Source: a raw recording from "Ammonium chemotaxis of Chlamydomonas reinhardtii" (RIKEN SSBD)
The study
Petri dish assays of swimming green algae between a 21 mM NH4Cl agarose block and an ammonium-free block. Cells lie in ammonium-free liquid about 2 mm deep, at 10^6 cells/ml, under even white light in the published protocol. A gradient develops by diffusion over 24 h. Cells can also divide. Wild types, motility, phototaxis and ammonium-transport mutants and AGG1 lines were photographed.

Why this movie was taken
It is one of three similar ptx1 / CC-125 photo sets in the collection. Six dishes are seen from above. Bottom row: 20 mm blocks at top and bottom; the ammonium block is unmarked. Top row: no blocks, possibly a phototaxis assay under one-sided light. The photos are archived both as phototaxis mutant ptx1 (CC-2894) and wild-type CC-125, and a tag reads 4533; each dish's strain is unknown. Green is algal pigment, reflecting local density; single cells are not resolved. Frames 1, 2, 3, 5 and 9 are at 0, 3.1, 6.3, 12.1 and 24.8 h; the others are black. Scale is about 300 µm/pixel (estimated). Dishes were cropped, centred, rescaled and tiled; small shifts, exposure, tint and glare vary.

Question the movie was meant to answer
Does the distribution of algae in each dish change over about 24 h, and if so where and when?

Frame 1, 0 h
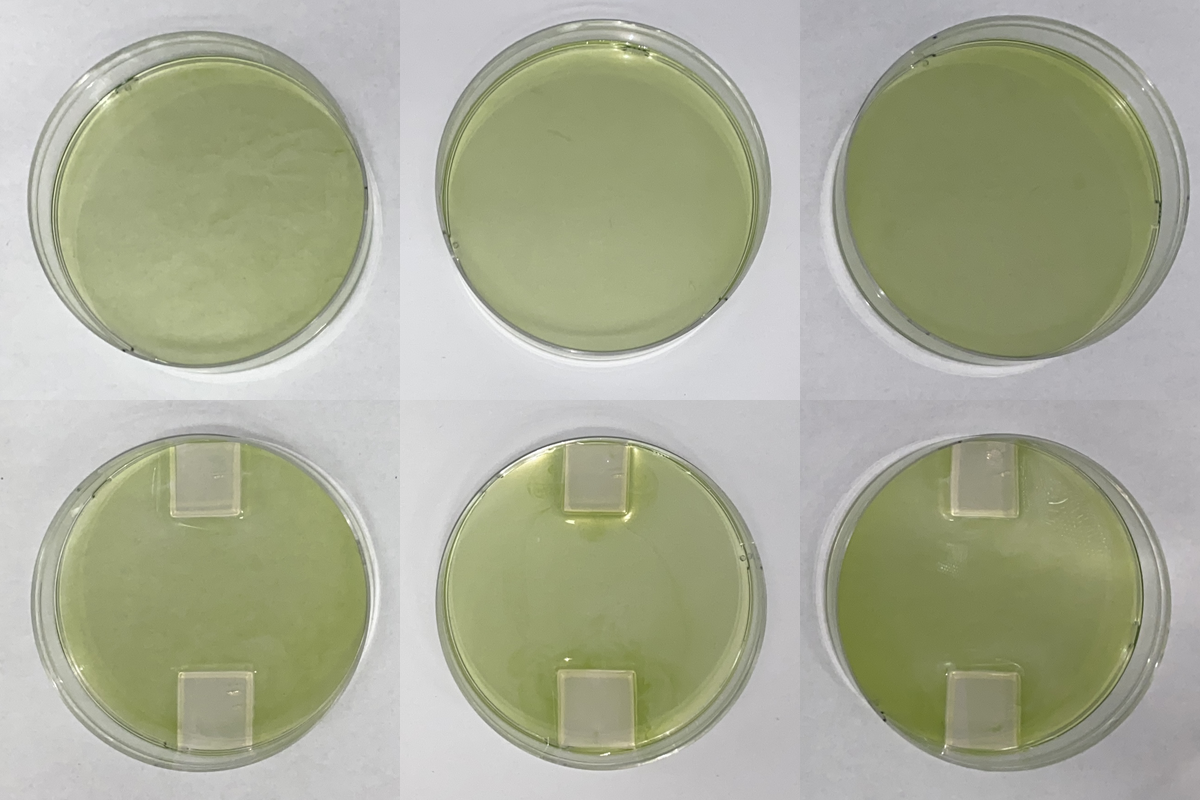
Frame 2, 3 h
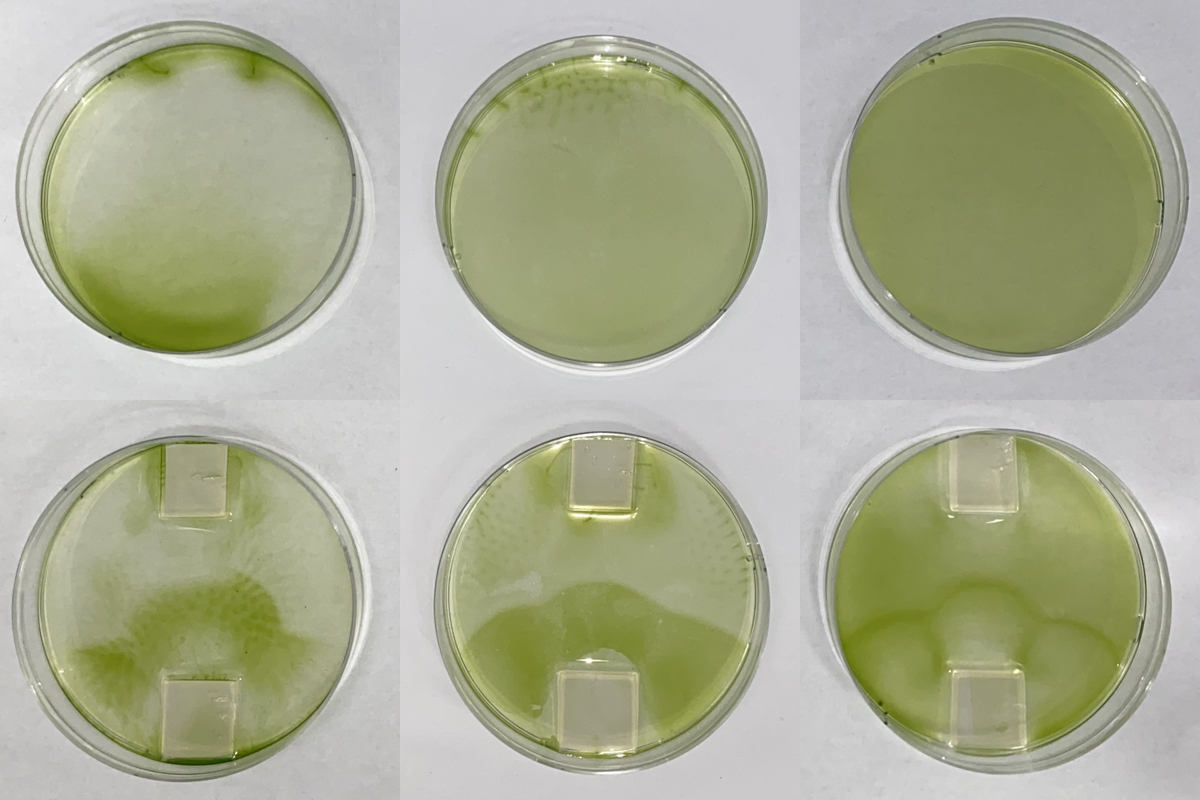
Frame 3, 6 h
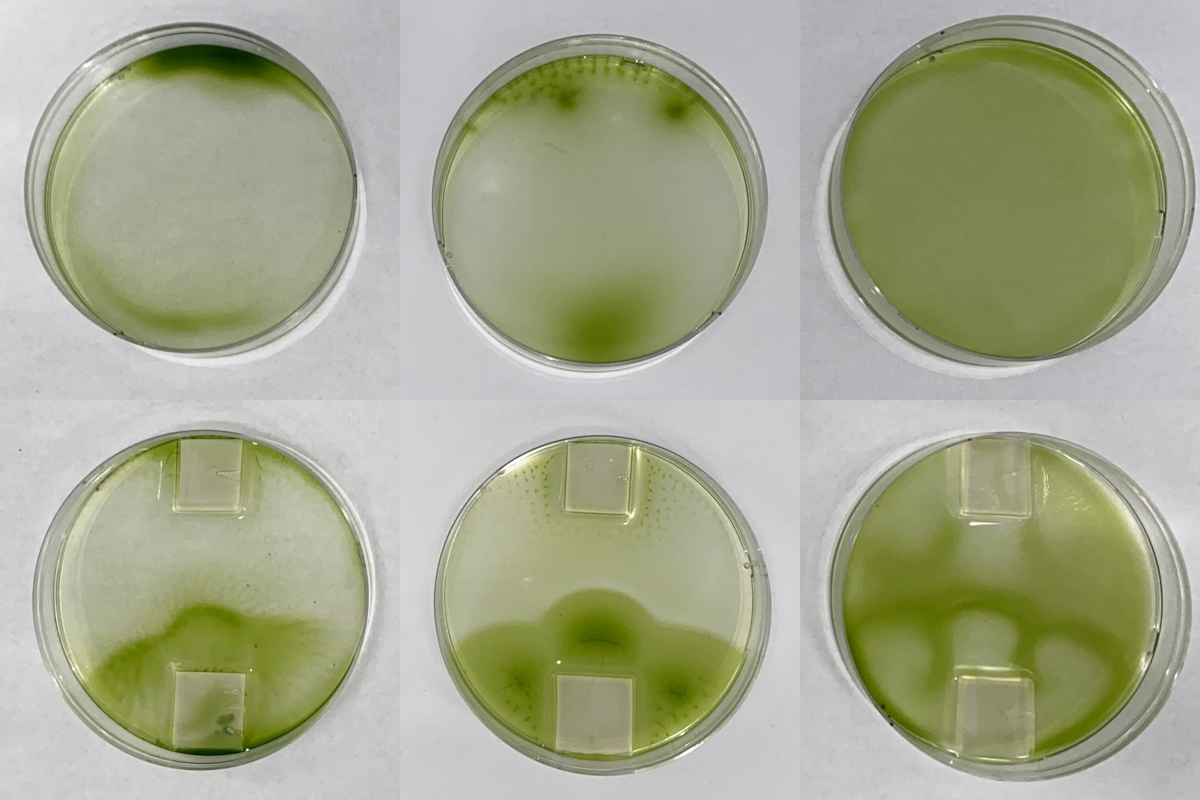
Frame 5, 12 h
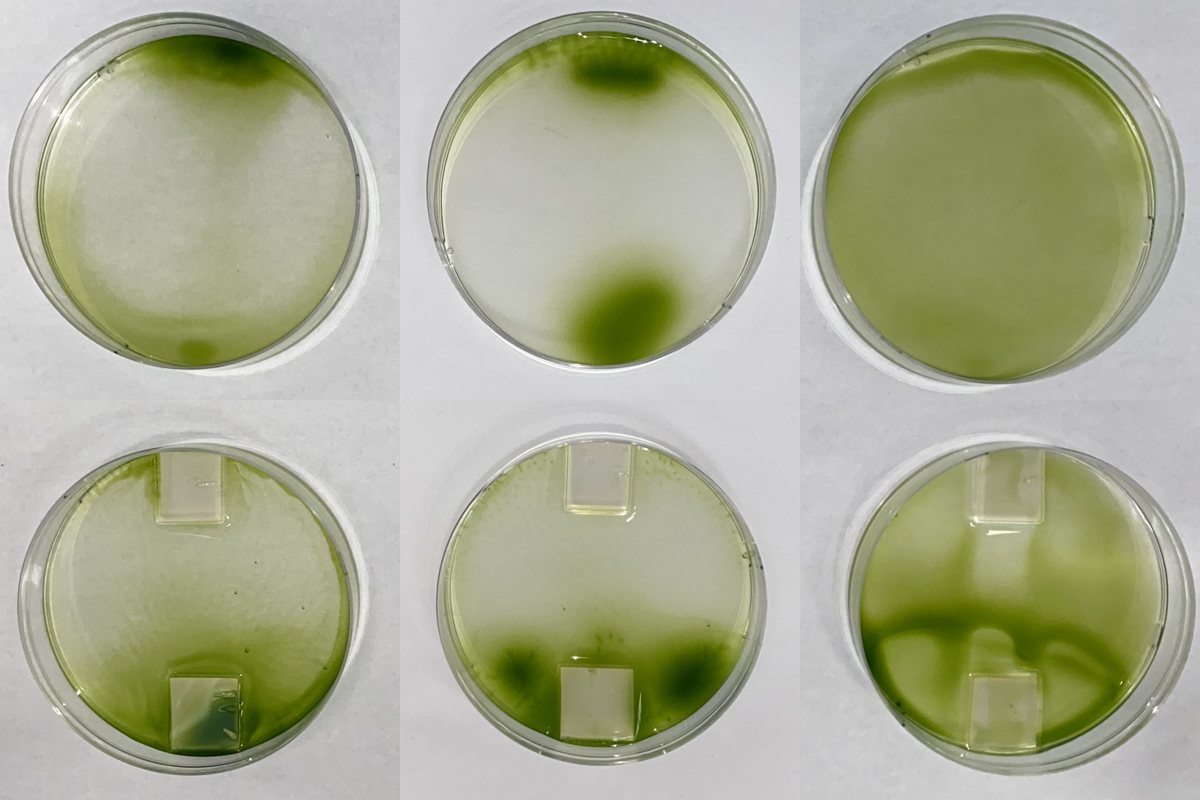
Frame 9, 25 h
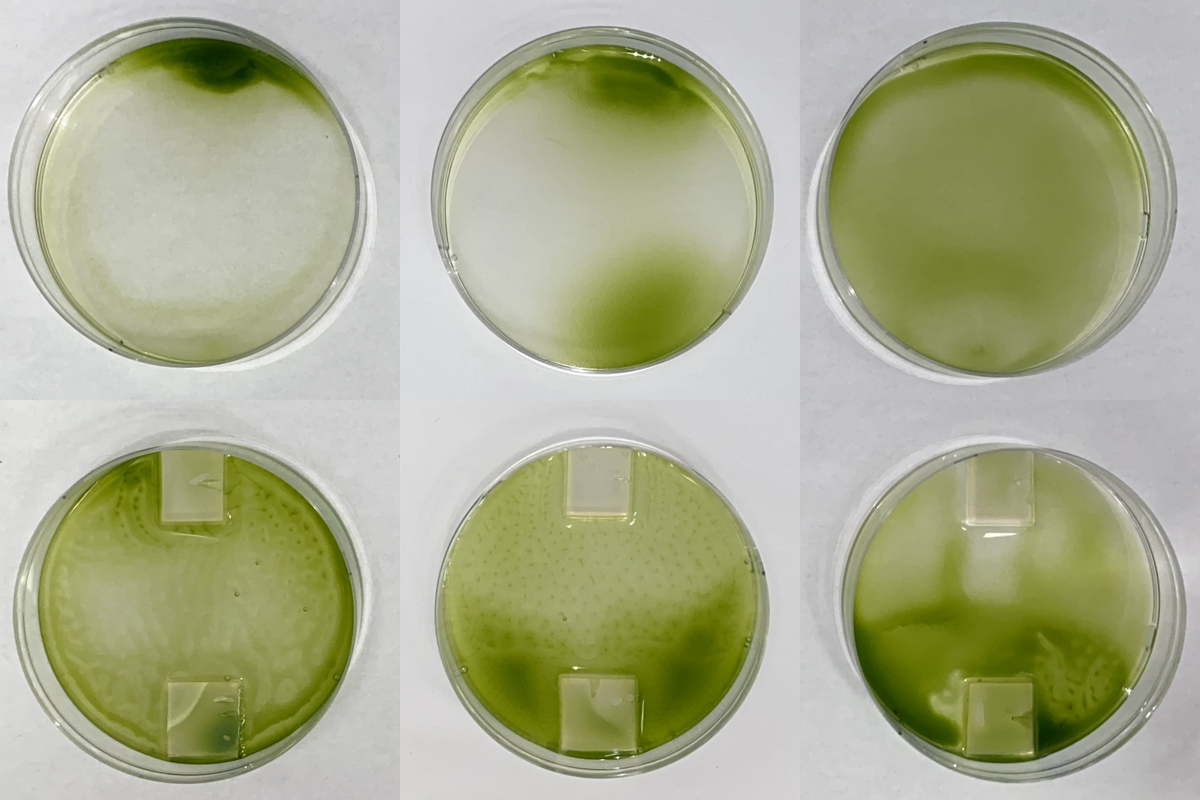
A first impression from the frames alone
Plume spots begin in the sparse liquid while the dense lobes stay mostly smooth. Frames: at 3 h rows of small spots and dashes lie near the side rim outside the lobes, and at 6 h around the upper gel, both in pale regions. The much denser lobes are smooth apart from a few spots in the flanking cores. By 25 h spots cover most of the dish. Known: bioconvection is normally favoured by higher cell density. Inference: salty liquid along the floor may stably stratify the lobes and suppress sinking plumes until it mixes; alternatively, lobe cells have stopped swimming upward or sit on the floor. The mottled front of the left dish at 3 h argues against complete suppression.

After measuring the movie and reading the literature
Early algal spots often avoid the denser patches
At three hours, in two of three repeats of one gel-block dish, swimming algae formed small dark spots in the thinner liquid while the thicker green patches by one gel were almost free of them; the third repeat was spoiled by speckle, and the cause was not tested.

The cause was not tested. There is no side view, no motion, no measurement of salt and no salt-only control, so only the position of the spots can be judged.

Chlamydomonas cells are slightly denser than water and tend to swim upward; gathered near the surface, they sink in narrow plumes that look like dark spots from above. More cells should normally favour this (established knowledge). At 3 h the middle block dish shows the reverse in two of three repeats. Per 10,000 pixels there were about 7 spots in the dense lobes against 24 elsewhere in the main movie, and 9 against 48 on 10_29. On 11_1 the count goes the other way, 49 against 26, mostly because a film or moisture speckles the lobes. At 6 h only one of three repeats agrees by count (21 against 40); the others give 32 against 20 and 26 against 20. In the main movie those lobe detections are largely dashes in the flanking cores, rim spots and an arc, with smooth liquid between, but that is a judgement by eye. At 12 h the cores carry radial dashes, so the lobes are no longer smooth.

Pigment alone does not explain the gap at matched strength: artificial spots placed in the lobes at 3-6 h were recovered 291 times in 305. Weaker spots were recovered 205 times in 304, and only 10 in 58 in the main movie at 3 h. A photograph from above sums the whole depth, so weak plumes or a dense floor layer could still look smooth. Nor is the spot-bearing liquid the emptiest: in four of six early frames it is denser than spot-free pale liquid, and in two about equal.

Salty liquid under the lobes is possible, since one millimolar ammonium chloride weighs about as much as the cells' excess mass, and the paper's dye spread 32 times faster than molecular diffusion, which its authors attribute to image processing. Against it, vertical salt differences in 1.6 mm of liquid fade within minutes, and the estimated steady stratification is below the cells' own excess. Dense fronts in left dishes are mottled, and dense patches in block-free dishes are mostly smooth without any gel, though possibly under one-sided light and without a detection test.

I lean weakly toward cells in the lobes no longer forming a top-heavy layer; a broad sideways flow is a close rival. The nearest paper opened, PMC10319813, probably uses these photos, calls the lobes collective migration and does not mention plumes in the text read. Bioconvection in stratified water is already studied (cited). What remains is a modest new case. A side view with dye and a salt underlayer without ammonium would decide.

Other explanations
1. Dense ammonium liquid stabilises the lobes (first reader's idea), about 20%. FOR: 1 mM NH4Cl adds about 0.017 kg/m3, similar to the excess weight of 10^6 cells/ml (0.013-0.026; assumed size and density). Lobes mirror the free gel faces. The paper's dye spread with apparent D 1.42e-4 cm2/s, 32 times the published 4.4e-6, which flow could explain; the authors blame image processing. AGAINST: liquid about 1.6 mm deep, vertical differences relax in about 140 s, and a crude estimate of sustained stratification is 0.0001-0.009 kg/m3, below the cells' own excess. Left dishes have mottled dense fronts with similar blocks. Smooth dense patches occur without gel. Which block holds ammonium is not marked.
2. Broad sideways overturning sweeps away small plumes, about 20%. FOR: lateral density differences drive flow without a threshold (PMC13014229); radial dashes in cores. AGAINST: flow not measured.
3. Top view hides plumes, about 10%. Each pixel sums the whole depth, so a dense floor layer or low-contrast plumes could look smooth. AGAINST: 291/305 recovery at matched amplitude. FOR: half-amplitude 205/304 and 10/58 in main at 3 h.
4. Film, lid moisture or strain effects, about 10%. They explain speckle in other2 and blotches in main at 3 h but not the regular spot lattice, visible on 3 of 3 days.

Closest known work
Nearest opened: PMC10319813 (much of the text read): same assay and probably the same photos; lobes called collective migration. Left as new: only that spots are scarce in the lobes early, in 2 of 3 repeats.
PMC12806025 (passages opened): plume lattice in Bacillus, Rayleigh number proportional to density times depth cubed, plumes absent above about 5x10^10 cells/ml. Same: lattice, and density not always favouring plumes; differs: bacterium, sealed chamber, far higher density.
PMC13014229 (passages opened): light-concentrated Chlamydomonas drive threshold-free lateral rolls; no ammonium or spot lattice.
PMC10756677 (passages opened): bacterial bioconvection in a salt-stratified lake, absent in one month despite higher cell number. It cites Bearon & Grünbaum 2006, 'Bioconvection in a stratified environment: experiments and theory' (not opened), by title the nearest known physics.
No paper found on plume suppression around an ammonium source in Chlamydomonas (searches).

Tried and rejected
Detector without a roundness test counted fronts and arcs, giving more lobe than pale detections per area at 6 h in 3 of 3 dishes (39.9 v 19.9, 30.6 v 10.8, 57.9 v 37.6). With the round-spot test it is still higher in the lobe in 2 of 3 at 6 h, so 'smooth until 6 h' was dropped as a counted claim. Late absence is not claimed: recovery falls to 31/40 (other3 12 h) and 23/34 (other2 25 h). The control script failed once and was rerun with another background sample. Flow and stratification figures are order-of-magnitude. Left and right dishes contain many edge detections; only large differences used. Not run: injection in block-free and left dishes; manual separation of arcs and speckle from spots.

